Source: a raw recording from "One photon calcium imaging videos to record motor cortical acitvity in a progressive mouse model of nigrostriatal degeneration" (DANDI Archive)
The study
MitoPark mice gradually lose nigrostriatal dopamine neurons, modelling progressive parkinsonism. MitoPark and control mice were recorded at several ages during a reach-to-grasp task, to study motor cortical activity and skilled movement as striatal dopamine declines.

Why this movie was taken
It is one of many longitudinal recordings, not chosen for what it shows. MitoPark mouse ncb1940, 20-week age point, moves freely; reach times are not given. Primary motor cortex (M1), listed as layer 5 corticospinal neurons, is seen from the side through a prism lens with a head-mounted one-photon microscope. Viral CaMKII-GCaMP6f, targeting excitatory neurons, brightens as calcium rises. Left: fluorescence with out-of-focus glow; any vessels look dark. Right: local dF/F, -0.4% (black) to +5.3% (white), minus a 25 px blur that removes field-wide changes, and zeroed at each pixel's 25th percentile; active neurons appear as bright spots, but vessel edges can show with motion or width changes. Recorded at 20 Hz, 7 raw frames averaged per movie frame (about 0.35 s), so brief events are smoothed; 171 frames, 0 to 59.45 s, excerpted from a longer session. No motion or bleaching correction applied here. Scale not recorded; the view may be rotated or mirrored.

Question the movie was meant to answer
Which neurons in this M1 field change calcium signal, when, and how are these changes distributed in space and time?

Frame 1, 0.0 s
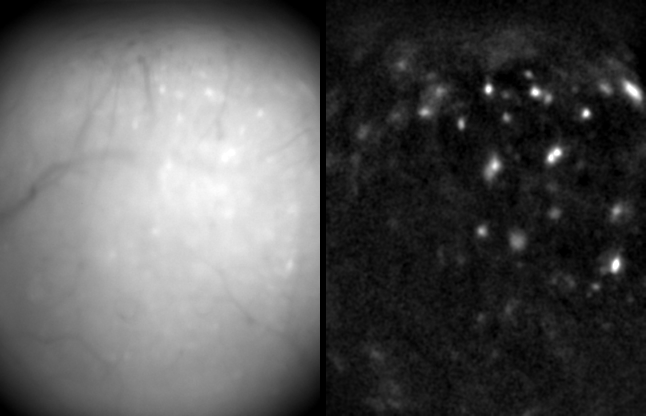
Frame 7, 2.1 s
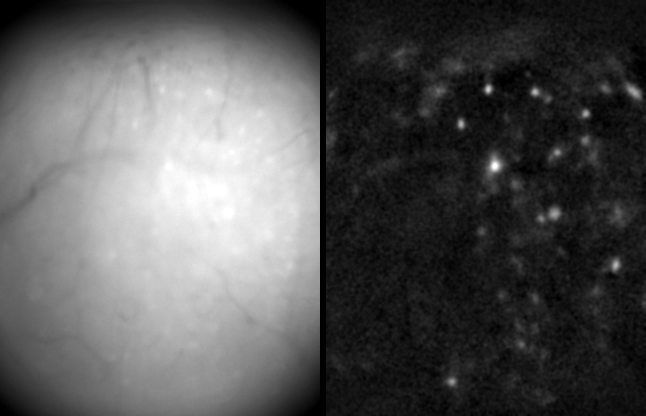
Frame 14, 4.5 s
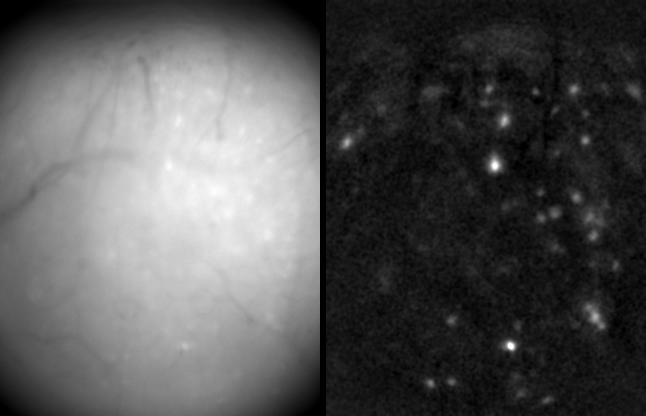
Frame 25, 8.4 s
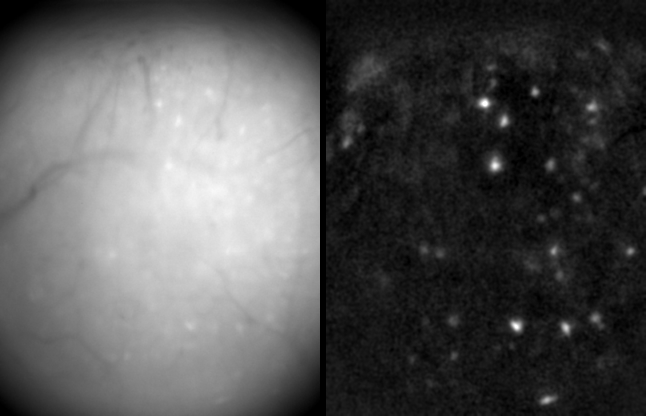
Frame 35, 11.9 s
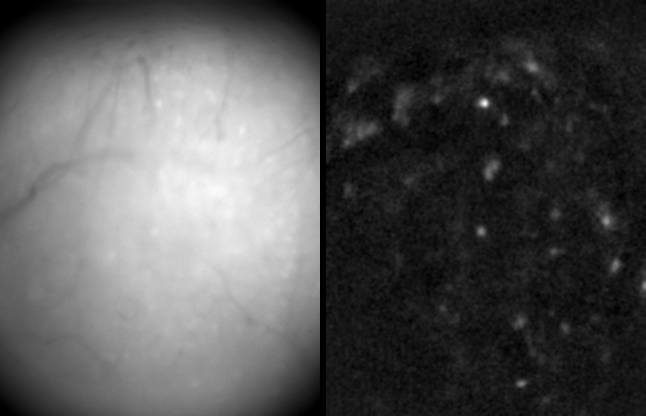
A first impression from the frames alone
One neuron alternates between two long active epochs and a long silence. The notes describe several separate cells here: one climbing at 9–10 s, an 'isolated cell' at 18.5 s, one 'just below' at 47 s and the 'neuron near the middle' at 50–59 s. On the contact sheets they share one fixed position. The source is lit at 0.0 s, in every sheet frame from 10.1 to 22.0 s, and in every one from 47.6 to 59.5 s. It is not apparent at this position in the frames shown from 25.2 to 45.8 s. Inference: one neuron enters and leaves a permissive state lasting over 10 s, with peaks at 10.1, 18.5 and 50.7 s inside the active epochs. That differs from independent short bursts. It could reflect behavioural state, slow synaptic drive, or up/down-like excitability changes.

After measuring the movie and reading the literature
Motor cortex neuron falls silent, then returns
In one 60-second clip from a mouse losing dopamine, one motor cortex cell gives several calcium bursts, stays flat for about 19 seconds and bursts again, which is common in the other movies too, including controls; the cause was not tested because there is no behaviour record.

Untested first: there is no behaviour video, so the cause of this cell's timing cannot be established, and this is one cell with one silence in one minute cut from a session of 26,349 raw frames.

What is seen is sound. The bright soma below the centre is one source, with the same centre in seven event windows and nearly identical footprints early and late. It decays from an earlier event, rests at 5-8.5 s, bursts near 10 and 18.5 s, reaches baseline by about 27 s, stays flat until 46.5 s and then bursts to the end. Transients of 0.5% planted in the silence are found 41 of 42 times, but 0.3% only 22 of 42, so small activity could continue. Movement and focus are stable.

Processing shapes part of the description. Averaging seven frames and an indicator decay of 2-3 s join a few bursts into an apparently continuous 'on' period. Setting zero at the 25th percentile and subtracting a local blur can shift the baseline but would not make bursts or remove them for 19 s. The excerpt's edges cut both active periods, so their lengths are unknown.

The 'permissive state' is weakly supported. Depending on which rises count as events, a gap this long has p=0.09 to 0.0001. The low end needs shoulders added by hand. The cell ranks 8 of 67, and none passes correction. Flanked gaps of at least 20 s occur in 21 of 67 testable cells here and in all five other movies, both controls included.

Its company adds something, with limits. Thirteen far cells share its timing and 17 oppose it, above every shifted comparison, though the first only narrowly (13 against a maximum of 12). Population activity after an intervening epoch differs less from that before than chance predicts (135 cells, p=0.0007; 63 spaced cells, p=0.004). Using event onsets the effect weakens (p=0.011), and with spaced cells it disappears (p=0.43). The best-fitting trace boundaries are not this cell's silence, and another MitoPark mouse also passes the onset test (p=0.002) (all).

A change of behaviour or arousal is the likeliest account (about 50%, inferred), with uneven event timing close behind (about 38%). Nothing links it to dopamine loss.

The source paper compares event rates in reach and non-reach epochs and may plot similar traces; the parts read do not analyse such silences. Slow, arousal-linked and opposed recruitment of single neurons is known in mouse frontal cortex (PMC6458908). Only a single anecdotal M1 instance is left as new, and this cell's corticospinal identity is unproven.

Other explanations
1. Independent, uneven event timing plus slow decay, noticed because this was one cell among many: about 38%. For: the longest-gap p is 0.05-0.09 for 6 onsets without the event cut by the clip edge, 0.02-0.06 for 7, and 0.0001-0.012 only if hand-added shoulders count as events; the cell ranks 8 of 67 and no cell in the movie passes false-discovery correction at q=0.1; 21/67 cells here and 4-23 per other movie have flanked gaps of 20 s or more. Against: excess of far cells sharing its timing and three of four main population tests.
2. Cell-autonomous excitability epoch or up/down-like state: about 8%. For: flat silence, sharp re-entry. Against: return to baseline at 5-8.5 s inside the supposed 'on' period; far partners; cortical up/down states last around a second (established knowledge). Membrane potential was not measured.
3. Focus, motion, background subtraction, or the cut of the excerpt: about 3%. Against: stable vessels and soma contrast, sub-pixel shifts.
4. Overlapping cells: about 1%. Against: footprint r=0.99.
5. Dopamine loss as cause: not supported. The single-cell pattern is in 2 of 2 controls; the trace-based population effect is in 1 of 4 MitoPark movies (3 mice).

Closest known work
Nearest opened: PMC6458908 (Okun 2019, passages read): single frontal-cortex neurons in awake mice change rate over tens of seconds, many anticorrelated with the population on slow timescales, infraslow changes largely set by arousal. Same: slow, opposed recruitment of single cortical cells. Differs: area, electrophysiology, head fixation, healthy animals, hours not one minute. What is left as new is only an anecdotal instance in M1 of a MitoPark mouse.
PMC13252005 (opened, partial): source study; same recordings and epoch framing, averages event rates and does not describe within-cell epochs in the parts read.
PMC5766587 (opened, passages; Kodama 2018): two anticorrelated ensembles at slow timescales in isolated mouse S1; in vitro and layer-segregated.
PMC12192352 (opened, passages): one-photon GCaMP6f in macaque deep-layer SMA/M1 at rest and reaching; coactivation and sequences; no long-epoch test in passages read.
PMC10175564 (opened by keyword, no match; otherwise abstract only): corticospinal activity during learning.
PMC3704462 and PMC11209674 (not opened, search abstracts only): behavioural state and M1 layer 5B firing; motor cortex modulation at transitions in rat grooming.

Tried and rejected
First event detector (merged deconvolution bins) fused the target's events into two; replaced by peak prominence, which still misses shoulders, so gap p-values depend on the event list.
On/off index: 20 cells above 0.7 did not exceed its null (mean 14.5, upper limit 22); 19 cells below -0.7 did exceed theirs (mean 9.4, limit 15.5). The raster was sorted by the epochs themselves and is not evidence.
Population test with boundaries taken from the target (p<0.001) is circular; superseded by boundary-searched tests, of which the thinned-onset version failed (p=0.43).
PC1 exceeded its null in all six movies, so it does not single out this one.
An earlier version said no other movie shows the population effect; the onset test in MP2769 (p=0.002) contradicts that.
16-week matching: registration r=0.52, one candidate at (145,217), active at 2-19 and 33 s; too uncertain to count as a repeat.
Behaviour alignment and CNMF-E unmixing over the full session: not possible here.

